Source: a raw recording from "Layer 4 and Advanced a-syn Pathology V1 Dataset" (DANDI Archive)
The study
Alpha-synuclein preformed fibrils (PFFs), which seed Lewy-like aggregates, were injected into mouse primary visual cortex (V1), and neuronal calcium was imaged there in vivo: layer 4 at 3-6 months after injection, and other mice at an advanced stage.

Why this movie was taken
It is one of many runs, visually stimulated or spontaneous, collected to follow V1 activity after injection; it was not chosen for what it shows. Live Scnn1a-Cre:GCaMP8s mouse 1085, 4 months after injection; the file does not say whether it got fibrils or was a control. Two-photon imaging of GCaMP8s, mainly in layer 4 excitatory neurons; it brightens when they fire and does not label aggregates. The run is labelled DG, read as drifting gratings; stimulus times are not stored. Left: fluorescence, fixed contrast. Right: same field, dF/F against each pixel's 30th percentile in this clip, 0% (black) to +118% (white); fine speckle is noise, embossed edges are tissue motion. Raw rate 10 Hz, 4 frames averaged: 150 frames, 0.4 s apart, 0-59.6 s, excerpted from raw frames 331-930 of 1500. Rigidly aligned and smoothed; bleaching not corrected. Scale not recorded; view may be rotated or mirrored.

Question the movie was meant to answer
Which cells in this field change in calcium during the visual stimulation run, when, and are changes shared or individual?

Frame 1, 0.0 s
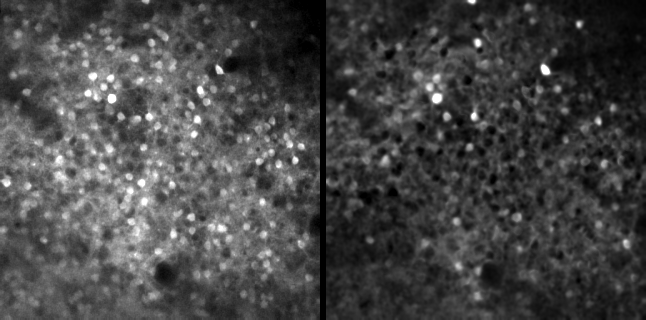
The field is a sheet of mostly layer 4 excitatory neurons in mouse V1, packed as small round somata in a haze of their own dendrites and local axons; the large dark gaps where no GCaMP8s signal arises are probably blood vessels. In V1 generally, these cells receive visual input from the thalamus, amplify it through recurrent connections and pass it on, mainly to layer 2/3, while local inhibition keeps firing sparse and selective. Spikes open voltage-gated calcium channels, and the calcium that enters brightens GCaMP8s. The run asks which cells are recruited during presumed drifting gratings, and whether alone or together. Fibril-seeded synuclein could disturb that balance, but this mouse's treatment is unknown and aggregates are unlabelled.

At the start, a shared bout is under way, with a minority of neurons far above their own baselines, including a very bright cell with dimmer active neighbours and a separate cell beside a dark vessel-like gap. Neuropil calcium is raised by about 25%, and the somata in focus rise nearly as much, about 20%, part of which is probably out-of-focus neuropil mixed into each cell body. The many dark discs are therefore not evidence of silent cells; most lie where the clip-wide baseline includes somata that are not in focus now. Neurons bright in raw fluorescence but not in dF/F probably differ in indicator expression or resting calcium. One frame cannot separate a grating response from ongoing activity.

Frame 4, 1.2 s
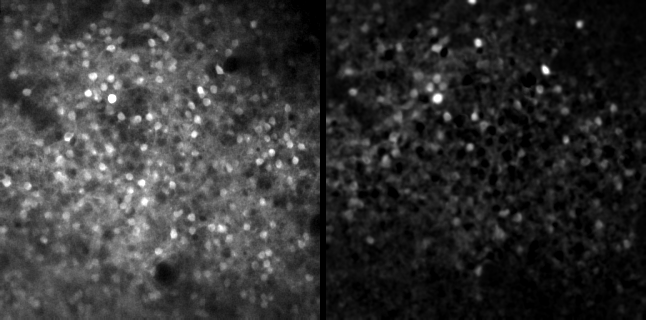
The local network is coming down from a shared bout of activity. Calcium in the neuropil, the mesh of dendrites and axons between somata, falls progressively from 0.4 s on, most completely in the half of the field around and beyond the large lower vessel-like gap, while the neuropil near the brightest cell group keeps some signal. A fall spread over about a second fits calcium clearance and GCaMP8s decay after many fibres stop firing together, perhaps as a grating response or a brief aroused state ends. Slight axial movement could contribute, though somata keep their shapes.

Individual cells do not simply follow. The brightest neuron stays high, suggesting continued firing or slow clearance after a strong burst, while the cell beside the upper vessel-like gap and several others dim. One soma in the right half brightens as the neuropil around it fades, so its drive is probably its own. The activity thus has a shared component with cell-specific firing on top.

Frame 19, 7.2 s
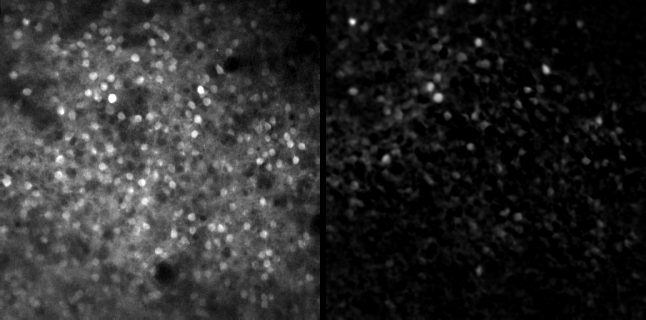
The network quietens between brief returns of shared activity, while a sparse set of neurons keeps its own timing. Calcium in the neuropil falls unevenly to 3.6 s, rises again at 4.4 s and at 5.6 s, and is lowest by 6.8 s. One burst followed by GCaMP8s decay cannot explain this, so common input was probably renewed at least twice before it lapsed.

The brightest neuron stays high to about 3 s and then declines with fluctuations, while its immediate neighbour strengthens by 3–4 s and ends nearly as active, so adjacent cells are not locked together. A soma below them peaks near 2.4 s and fades gradually. The cell beside the upper vessel-like gap is strong again at 3.2 s, so its earlier dimming was not a lasting shutdown; it weakens later. A neuron in the upper-left corner brightens to a peak at 6.8 s against the falling background, probably from its own drive.

One left-central neuron fires at 1.6 s, falls back, and fires again at 5.6 s, each time for about a second. The focal plane is steady throughout, so these are real transients, possibly repeated responses to something recurring about every 4 s.

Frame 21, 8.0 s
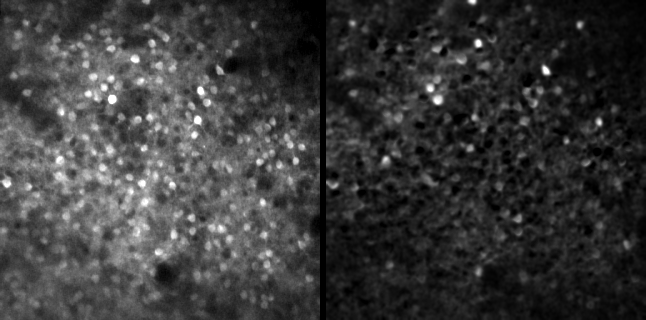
The quiet spell ends as shared activity returns. Calcium in the neuropil rises across the field by 7.6 s and further by 8.0 s, including the region around the lower vessel-like gap that had fallen furthest. The somata in focus rise with it, by roughly 12% against about 14% in the neuropil, so the renewed activity probably combines synaptic and axonal drive in many processes with weak firing or out-of-focus signal in the cell bodies. A grating onset or a change in arousal could cause this.

A few neurons rise far more than the network: the cell beside the upper vessel-like gap strengthens steadily, the bright adjacent pair climbs again, and a soma at the field's edge brightens, suggesting that the common input is pushing already excitable cells to fire. The upper-left corner neuron, which peaked at 6.8 s, fades instead, so its burst was brief and independent.

The crescent-shaped edges on many somata at 8.0 s come from a sideways shift of about a tenth of a soma's width, with the focal plane unchanged. That makes crescents poor evidence of firing in single cells, but it cannot produce the field-wide rise.

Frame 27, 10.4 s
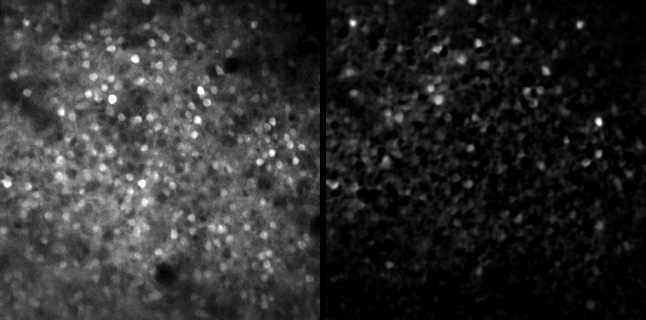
The shared drive comes as a second, slightly stronger bout and then lapses, while activity passes among individual neurons. Calcium in the neuropil stays modestly raised to 8.8 s, dips at 9.2 s, exceeds its 8.0 s level at 9.6 s and is low again by 10.4 s, especially around the lower vessel-like gap. The return at 8.0 s was therefore the first of two short bouts 1.6 s apart, not a sustained response.

A neuron above the bright adjacent pair rises from 7.6 s, peaks sharply at 8.8 s and has lost about half its signal by 10.4 s, as expected for a spike burst followed by slowing firing and calcium clearance. The pair and the cell beside the upper vessel-like gap decline over the same period. Two neurons in the cluster at the right side of the field behave differently: one strengthens by 8.4 s and stays high, while its neighbour climbs from 8.8 s to a peak at 9.6–10.0 s and falls quickly. The upper-left corner neuron jumps at 9.6 s, together with the second bout. Such staggered timing suggests cell-specific drive on top of the common input, possibly different stimulus preferences.

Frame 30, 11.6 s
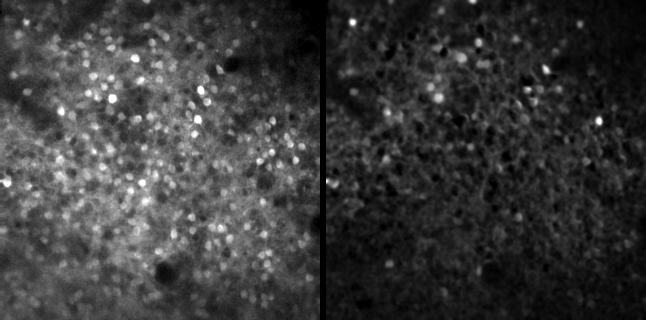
Shared drive returns abruptly after a lull. Calcium in the neuropil stays low through 10.8 and 11.2 s, then rises across nearly the whole field by 11.6 s. A rise within one 0.4 s step fits many axons and dendrites becoming active nearly together, as GCaMP8s rises faster than it decays. Thin strands, probably dendrites or axons, now stand out between somata. Somata in focus gain almost as much as the neuropil, about 12% against 15%, though very few exceed 30%, so widespread input again seems to raise most cell bodies only slightly, some of it through out-of-focus signal. Grating onset or arousal could be the cause; the vessel-like gaps stay dark, which argues against stray light.

The leading neurons were active before this rise. The cell beside the upper vessel-like gap strengthens from 10.4 to 11.2 s and stays high, while the brighter cell of the adjacent pair partly recovers by 10.8 s. In the right-hand cluster, the first neuron to strengthen remains bright, but its later-rising neighbour has faded by 10.8 s, so its activity was brief. These cells need not have waited for the shared drive.

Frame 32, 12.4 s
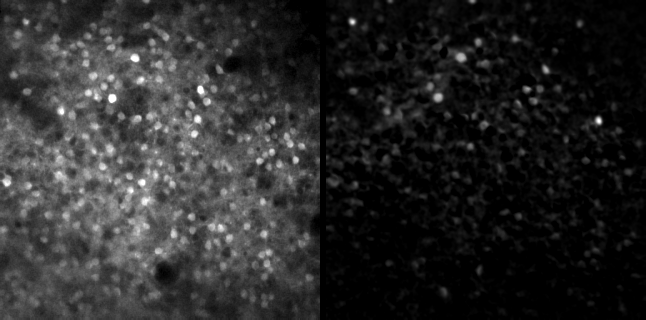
The shared activity collapses almost as soon as it appeared, leaving a few neurons active. Calcium in the neuropil drops sharply by 12.0 s and further by 12.4 s, most completely around the lower vessel-like gap, with some signal remaining near the bright pair. The rise at 11.6 s was therefore a transient, as expected for a brief synchronous volley followed by calcium clearance. The focal plane stays steady here, and the change from crescents to fuller discs below the upper vessel-like gap reflects only a slight sideways shift. Prominent rises at about 4.4, 8.0 and 11.6 s lie nearly 4 s apart, so a repeating stimulus may be pacing some of the common input.

Somatic calcium follows other time courses. The brighter cell of the pair stays high, and the first-active neuron of the right-hand cluster dips only slightly, which suggests continued firing, while the pair's dimmer partner fades. The cell beside the upper vessel-like gap holds at 12.0 s, then weakens. The neuron above the pair rose with the shared bout by 11.6 s and keeps most of that calcium at 12.4 s, so its firing outlasts the input that accompanied its rise.

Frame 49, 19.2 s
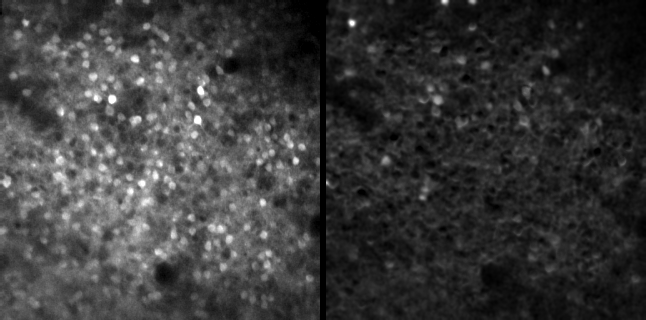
The network keeps switching between brief shared activity and quiet, while individual neurons fire on their own schedules. Calcium in the neuropil is raised at 13.6 s, nearly absent at 14.8 s, raised again at 16.0 s, low by 18.0 s and high at 19.2 s. The strong rises at 11.6, 16.0 and 19.2 s again come roughly 4 s apart, which fits common input partly paced by a repeated stimulus, although the stimulus times are unknown. At 19.2 s the lower vessel-like gap stays dark as the neuropil around it brightens, which argues against stray light.

The cell beside the upper vessel-like gap peaks at 16.0–16.8 s, holding its calcium as the neuropil falls, then weakens by 18.0 s. A central neuron brightens from 16.0 s, peaks at 16.8 s and has lost over half by 18.0 s, consistent with a short spike burst. The right-hand cluster's first-active neuron fluctuates but is still bright at 16.8 s, then declines.

At 19.2 s the focal plane moves: many somata change in outline at once, so simultaneous losses and gains in this frame need not be changes in firing. The upper-left corner neuron had already lit up at 18.8 s, before the shift, so its return is probably real.

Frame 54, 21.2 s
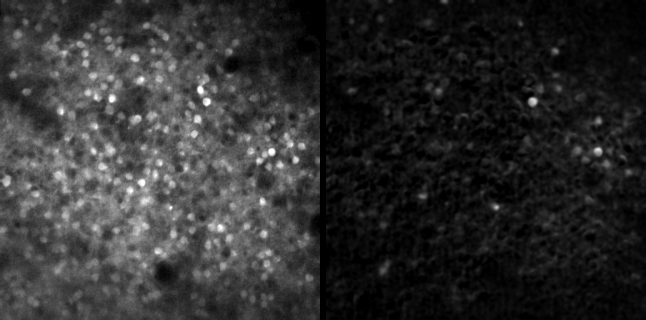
A different set of neurons dominates as the shared bout that was under way at 19.2 s ends, but part of this handover comes from the focal plane, which has moved and reaches its greatest displacement near 20.4 s. Calcium in the neuropil stays raised through 20.4 s, drops by 20.8 s and is low almost everywhere at 21.2 s, which fits waning common input followed by calcium clearance.

The upper-left corner soma and one neuron at the top edge lose most of their signal by 20.8–21.2 s, and a second top-edge neuron about half, through reduced firing or loss of focus. A neuron a short way below the upper vessel-like gap brightens abruptly at 20.0 s and stays a full, bright disc as the neuropil falls. Its soma was already visible in the raw fluorescence and keeps its outline, so continued firing or slow clearance after a burst is likelier than movement. A left-central neuron peaks at 20.4 s and has faded by 21.2 s, consistent with a short burst.

In the right-hand cluster, one neuron leads at 20.0–20.4 s, then a close neighbour strengthens and dominates by 21.2 s. Recruitment is therefore local but staggered, perhaps through different stimulus preferences. A small bright spot emerging at 21.2 s remains uncertain.

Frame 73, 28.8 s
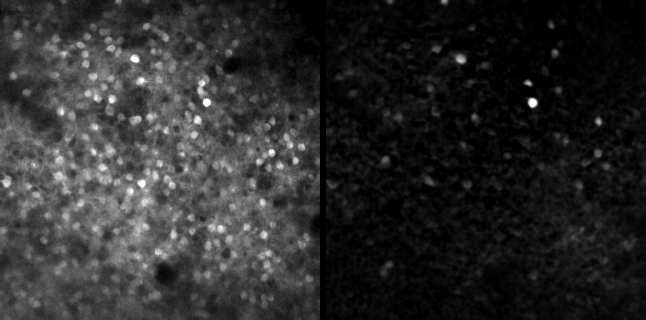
A single neuron now dominates an otherwise quiet network. The cell below the upper vessel-like gap that lit up at 20.0 s dims by 22.4 s, as neuropil calcium almost vanishes, then surges by 23.6 s alongside a modest neuropil rise. It stays at the display's ceiling through 28.8 s even as the neuropil falls again. GCaMP8s would decay well within five seconds, so repeated firing probably sustains it. A faint strand below it at 23.6 and 26.4 s may be its dendrite. The cell just above it also brightens, but as a partial disc beside a dark patch, so movement may contribute.

Activity in the right-hand cluster moves on: its dominant neuron at 21.2 s weakens, and an upper neighbour, the cluster's first-active cell, peaks at 24.4 s and stays moderately bright to about 26.4 s. The neuron above the earlier bright pair, left of the upper gap, climbs from 28.0 s and peaks at 28.4 s during a small shared rise, fading slightly by 28.8 s, so common input probably helped start its burst. The small spot seen at 21.2 s peaked at 21.6 s and faded by 23.2 s, so it was probably real activity in a small structure.

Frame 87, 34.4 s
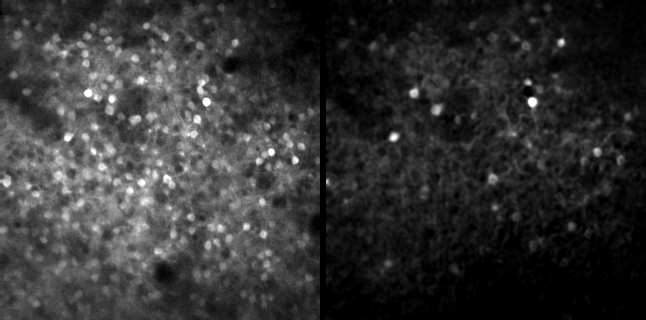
The dominant neuron's long episode breaks off, the network falls nearly silent, and then shared input returns with a new set of active cells. The neuron below the upper vessel-like gap stays bright to 31.6 s and declines smoothly from 32.0 s, as calcium clearance would predict, losing most of its signal by 33.2 s. By 34.4 s it is at the ceiling again with a thin strand below, probably a dendrite. Tissue moves strongly along the imaging axis from 33.2 s and snaps partly back at 34.4 s, exactly when this cell reappears, so renewed burst firing and return to focus cannot be separated.

A left-central neuron lights up at 32.0 s with a slight shared rise, beside a dark crescent, and stays bright as neuropil calcium falls to its minimum at 32.4 s. As shared activity spreads by 33.2–33.6 s, a neuron further left brightens and persists; it is the cell that fired at 1.6 and 5.6 s, so its events fall at similar points of a 4 s cycle. A lower-central one, briefly active at 29.6 s, fires again at 33.6 s, also 4 s later, and fades. Two more left-sided neurons join by 34.4 s, while neuropil around the lower gap is already falling. The neuron left of the upper gap decayed within about two seconds of 28.4 s, consistent with a short burst.

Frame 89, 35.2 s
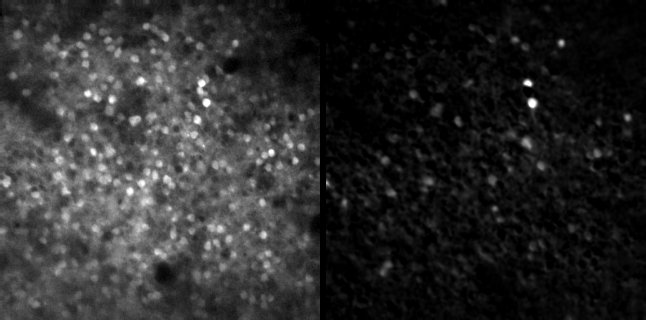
The shared bout ends within 0.8 s, and the neurons recruited with it fall silent while a local group stays bright. Calcium in the neuropil drops by 34.8 s and is nearly gone at 35.2 s. The three left-sided neurons lose signal together over the same frames, the lowest of them almost completely. Their parallel decline suggests that their spiking stopped when common input was withdrawn, leaving calcium to clear and GCaMP8s to decay.

The dominant neuron below the upper vessel-like gap stays at the display's ceiling, so its calcium does not depend on that input. The cell just above it strengthens to approach it, but the tissue is still shifting along the imaging axis and the soma between them remains darker than usual, so firing and refocusing from one stacked soma to another both remain possible. Two neurons below this pair also brighten as the neuropil falls, perhaps through shared local drive. A separate left neuron appears at 34.8 s and then weakens. The fine embossing at 35.2 s also reflects tissue movement, so fainter new discs are uncertain.

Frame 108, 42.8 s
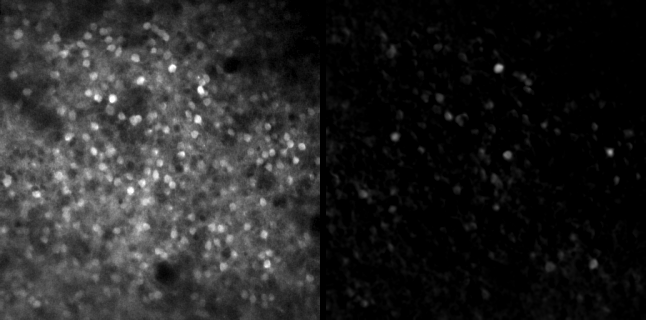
The long-firing neuron finally falls silent, and short bouts of shared activity recruit other cells. It dims by 36.4 s and is nearly dark by 37.6 s; its upper partner fades to 39.2 s, brightens again at 40.0 s and then wanes. At 42.8 s a bright resting soma occupies the former dark patch between them, so axial movement may have contributed to the partner's changes.

Neuropil calcium is nearly absent at 36.4 s, rises modestly by 37.2–37.6 s, mainly in the lower half of the field, vanishes by 39.2 s, jumps across the field at 39.6 s and peaks again at 41.6 s. The left-central neuron that fired at 33.6 s fires at 37.6 s and again at 41.6–42.0 s, yet not at 39.6 s. Spacing of about 4 s, skipping an intervening bout, suggests selective drive by one phase of a repeating stimulus. A central neuron is bright only around 37.6 s. Its neighbour appears at 39.6 s in one step and stays, as the focal plane shifts, so it may have come into focus as well as fired. Another neuron, left of the upper vessel-like gap, joins strongly at 41.6 s.

By 42.8 s the neuropil is low and most recruited cells are dimming, consistent with waning input and calcium clearance.

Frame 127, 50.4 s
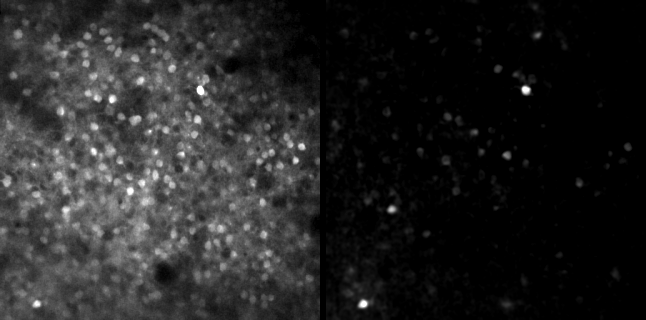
Strong firing passes to widely separated neurons while shared activity comes and goes briefly. Neuropil calcium rises across the field at 43.6 s and 45.2 s, is almost gone by 46.4 s, returns at 47.2–47.6 s and again weakly in the lower half at 49.2 s. With the 43.6 s bout, a neuron below the upper vessel-like gap flashes, still bright at 44.0 s, with fine strands running from it, probably dendrites; it is a cell further down than the earlier dominant neuron, which stays dark. In the right-hand cluster, the outermost neuron jumps at 45.2 s, dims, and rises again at 47.2–47.6 s before fading slowly.

The strongest cells are recruited around the 47.2–47.6 s bout. The lower-left corner neuron leads from 46.4 s in quiet neuropil, then the soma in the former dark patch and two other lower-left neurons brighten with the shared rise. The corner neuron and the dark-patch soma stay near the display's ceiling, with one dip, through 50.4 s, suggesting repeated firing after common input has gone; the others fade at different rates. The dark-patch soma's large, lasting rise, unmatched by its neighbours, makes real firing likelier than movement alone. A central neuron stays moderately active throughout.

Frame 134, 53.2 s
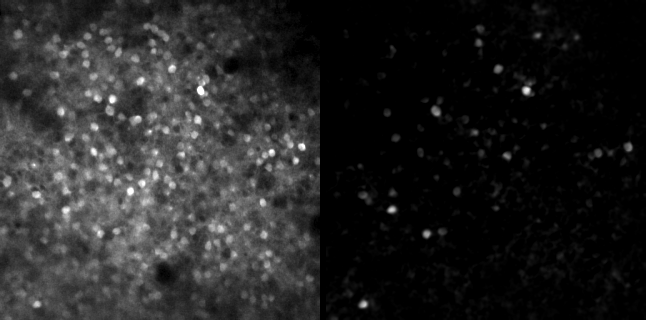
A brief bout of shared activity recruits two left-sided neurons, while cells that were already firing keep their own timing. Neuropil calcium rises modestly by 52.0 s, mostly in the lower half of the field, and is nearly gone by 53.2 s. One neuron near the left edge and one in the lower left jump to high calcium by 52.0 s. The first has mostly faded by 53.2 s, as expected after a short burst; the second dims but stays active, so common input may have triggered both without setting how long they fire.

Another lower-left neuron, already active, strengthens before this bout, by 51.2 s, and holds until 52.8 s, which suggests renewed spiking from its own drive. The corner neuron weakens from about 52.0 s, whereas the dark-patch soma stays bright until a slight decline at 53.2 s. The central neuron also wanes. Two right-hand cluster cells and a left-central neuron brighten as the neuropil quietens; the latter emerges as a partial disc, so movement may contribute.

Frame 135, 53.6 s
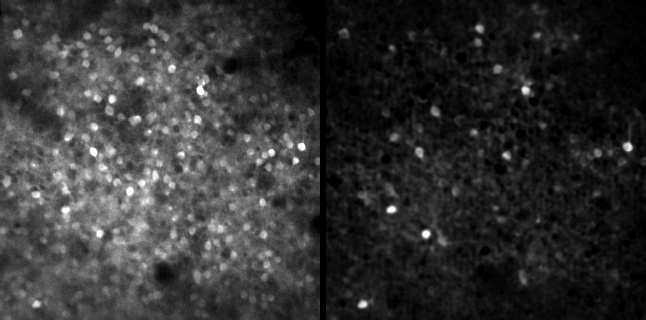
Shared input returns within one 0.4 s step, and neurons that were already firing respond most strongly. Calcium in the neuropil rises across most of the field from near silence, while the lower vessel-like gap gains little signal, again as if many axons and dendrites become active together. Dark discs within it mostly mark places where somata in focus earlier in the run have left the plane, so they do not show that cell bodies stay silent.

The two lower-left neurons still active at 53.2 s climb to the display's ceiling and the corner neuron recovers, so common input probably adds spikes in cells already near threshold. The outermost right-hand cluster neuron also strengthens, with a thin strand, probably a dendrite, now visible above it. A left-central neuron lights up anew, and the one that fired at 37.6 and 41.6 s brightens once more, again at the same point of a 4 s cycle. The dark-patch soma rises only modestly.

Several somata change shape or dim in raw fluorescence, and a disc beside one lower-left neuron becomes a streak, so tissue movement accompanies this rise. The animal may have moved, with arousal adding to the network's drive.

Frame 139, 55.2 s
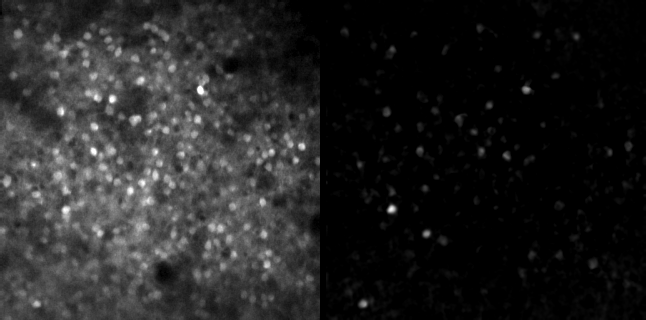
The latest shared bout dies away within about 1.5 s, and the neurons it pushed hardest lose calcium at different rates. Neuropil calcium falls sharply by 54.0 s, lingers faintly in the lower half of the field to 54.8 s and is almost gone at 55.2 s, as expected when common input stops and GCaMP8s decays.

Of the two lower-left neurons, one stays near the display's ceiling until a slight dip at 55.2 s, suggesting continued spiking, while the other declines steadily from 54.0 s. The corner neuron holds to 54.4 s before dimming, the outermost right-hand cluster neuron fades sooner, and the dark-patch soma wanes gradually. The neuron near the left edge that fired at 52.0 s instead peaks again at 54.4 s as the neuropil quietens, then fades, consistent with a brief burst of its own.

The streaked soma is a disc again by 54.0 s, so the tissue movement was short. The left-central cell that lit up at 53.6 s holds its signal at 54.0 s and has lost about half by 54.4 s, a course that fits a brief spike burst followed by calcium clearance.

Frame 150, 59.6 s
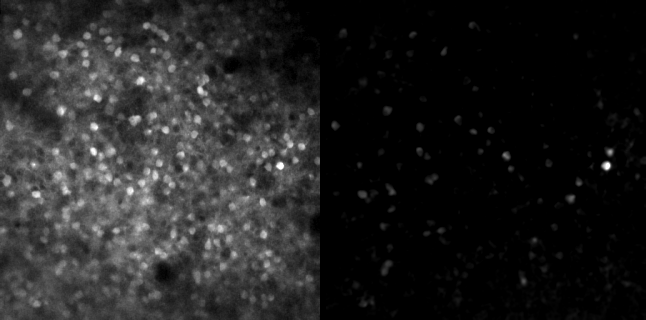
The lower-left group stops firing, and activity passes to the right-hand cluster around one last brief shared bout. The longest-lasting lower-left neuron stays bright to 56.4 s, has lost half its signal by 57.6 s and most of it soon after. The corner neuron and dark-patch soma have also faded almost completely by the end, as expected once spiking stops and calcium clears.

Neuropil calcium rises briefly at 58.0 s, more in the left and lower parts of the field, and is gone by 58.8 s; streaked edges show tissue movement then, so the peak is probably exaggerated. A left-edge neuron appears at 58.0 s and halves by 58.8 s. Near the right-hand cluster, one neuron peaks first, at 57.2 s, before the bout, and a lower neighbour at 58.4 s. Within the cluster, the cell that led at 20.0 s climbs from 57.2 s and is still very bright at 59.6 s in quiet neuropil, suggesting local or cell-specific drive to which common input only added.

Across the run, shared bouts are brief and individual firing often outlasts them. The neuropil and about a third of the most active cells follow a 4.0 s rhythm, probably the stimulus cycle, since two of three other grating runs share it clearly and two spontaneous runs do not; which grating drives which cell remains unknown.

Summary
Layer 4 excitatory neurons of V1 combine common input with cell-specific firing, and GCaMP8s reports the resulting calcium in somata and in the surrounding neuropil of dendrites and axons. A shared bout was fading at the start, and neuropil calcium was low by 6.8 s. Short bouts then recurred, for example at 8.0, 9.6, 11.6, 16.0, 19.2, 23.6, 33.6, 39.6, 43.6, 47.6, 52.0 and 53.6 s, most ending within one to two seconds. Beneath their irregular sizes runs a 4.0 s rhythm. Individual neurons added their own schedules. An adjacent pair and a cell beside the upper vessel-like gap led early. One neuron below that gap stayed bright from 23.6 to 31.6 s and was bright again at 34.4 s, though tissue movement clouds that return. A nearby soma and a lower-left corner neuron dominated around 48–50 s, and a right-hand cluster cell at 59.6 s. Repeated spiking probably sustained the long episodes, since GCaMP8s decays faster. The focal plane shifted at 19.2 s and around 33–36 s and drifted slowly besides, so some cells seem to appear or vanish for that reason.

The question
Partly answered. Changes are both shared and individual. Somata in focus rise and fall with the neuropil by a few to about 20%, partly through out-of-focus signal, and a few cells rise far more. Timing is partly periodic: the shared signal fits 4.0 s better than any other period from 2.5 to 9 s, explaining about a fifth of its variance. Of the 120 most active cells, 44 are best described by a cycle near 4 s, against 11 and 8 in two spontaneous runs; two of three other grating runs show it equally and one hardly does. The clearest is a left-central neuron that fires near 1.6, 5.6, 33.6, 37.6, 41.6 and 53.6 s. Others peak nearly half a cycle away, so cells prefer different phases. This is probably the grating cycle, and in layer 2/3 of V1 gratings modulate neuropil more reliably than somata (PMC5519560). The strongest, longest signals, such as the dominant neuron at 28.8 s and the corner neuron at 50.4 s, do not follow the rhythm and stand out in quiet neuropil. Without stimulus times no onset or orientation can be assigned, and one minute cannot establish tuning. Treatment is unknown, so nothing here bears on synuclein.

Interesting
1. A 4 s rhythm links neuropil and many neurons, with cell groups at different phases. It could reflect responses to grating onset and offset, or to different parts of each trial. Confidence is good for the rhythm, moderate for a visual cause. Recover stimulus times, average by trial, and repeat with a blank screen.

2. Single neurons stay active for seconds in a quiet network (23.6–31.6 s; about 48–53 s). This could mean preferred-stimulus drive, recurrent excitation or weakened inhibition. Sustained calcium is secure, its cause is not. Align repeated trials to gratings, compare fibril and control mice, and record from such cells electrically.

3. Some shared bouts coincide with axial movement (19.2, 33.2–34.4, 39.6 and 53.6 s), but others do not (8.0, 11.6 and 16.0 s). Arousal or locomotion may drive the network at the former, and the shifts themselves turn cells on and off in dF/F; most dark discs early in the run mark somata that come into focus later. The high neuropil dF/F at 0.0 s may also owe something to this drift or bleaching. Confidence is high for the shifts, low for a behavioural cause. Record running and pupil, with a calcium-independent red label and a z-stack.

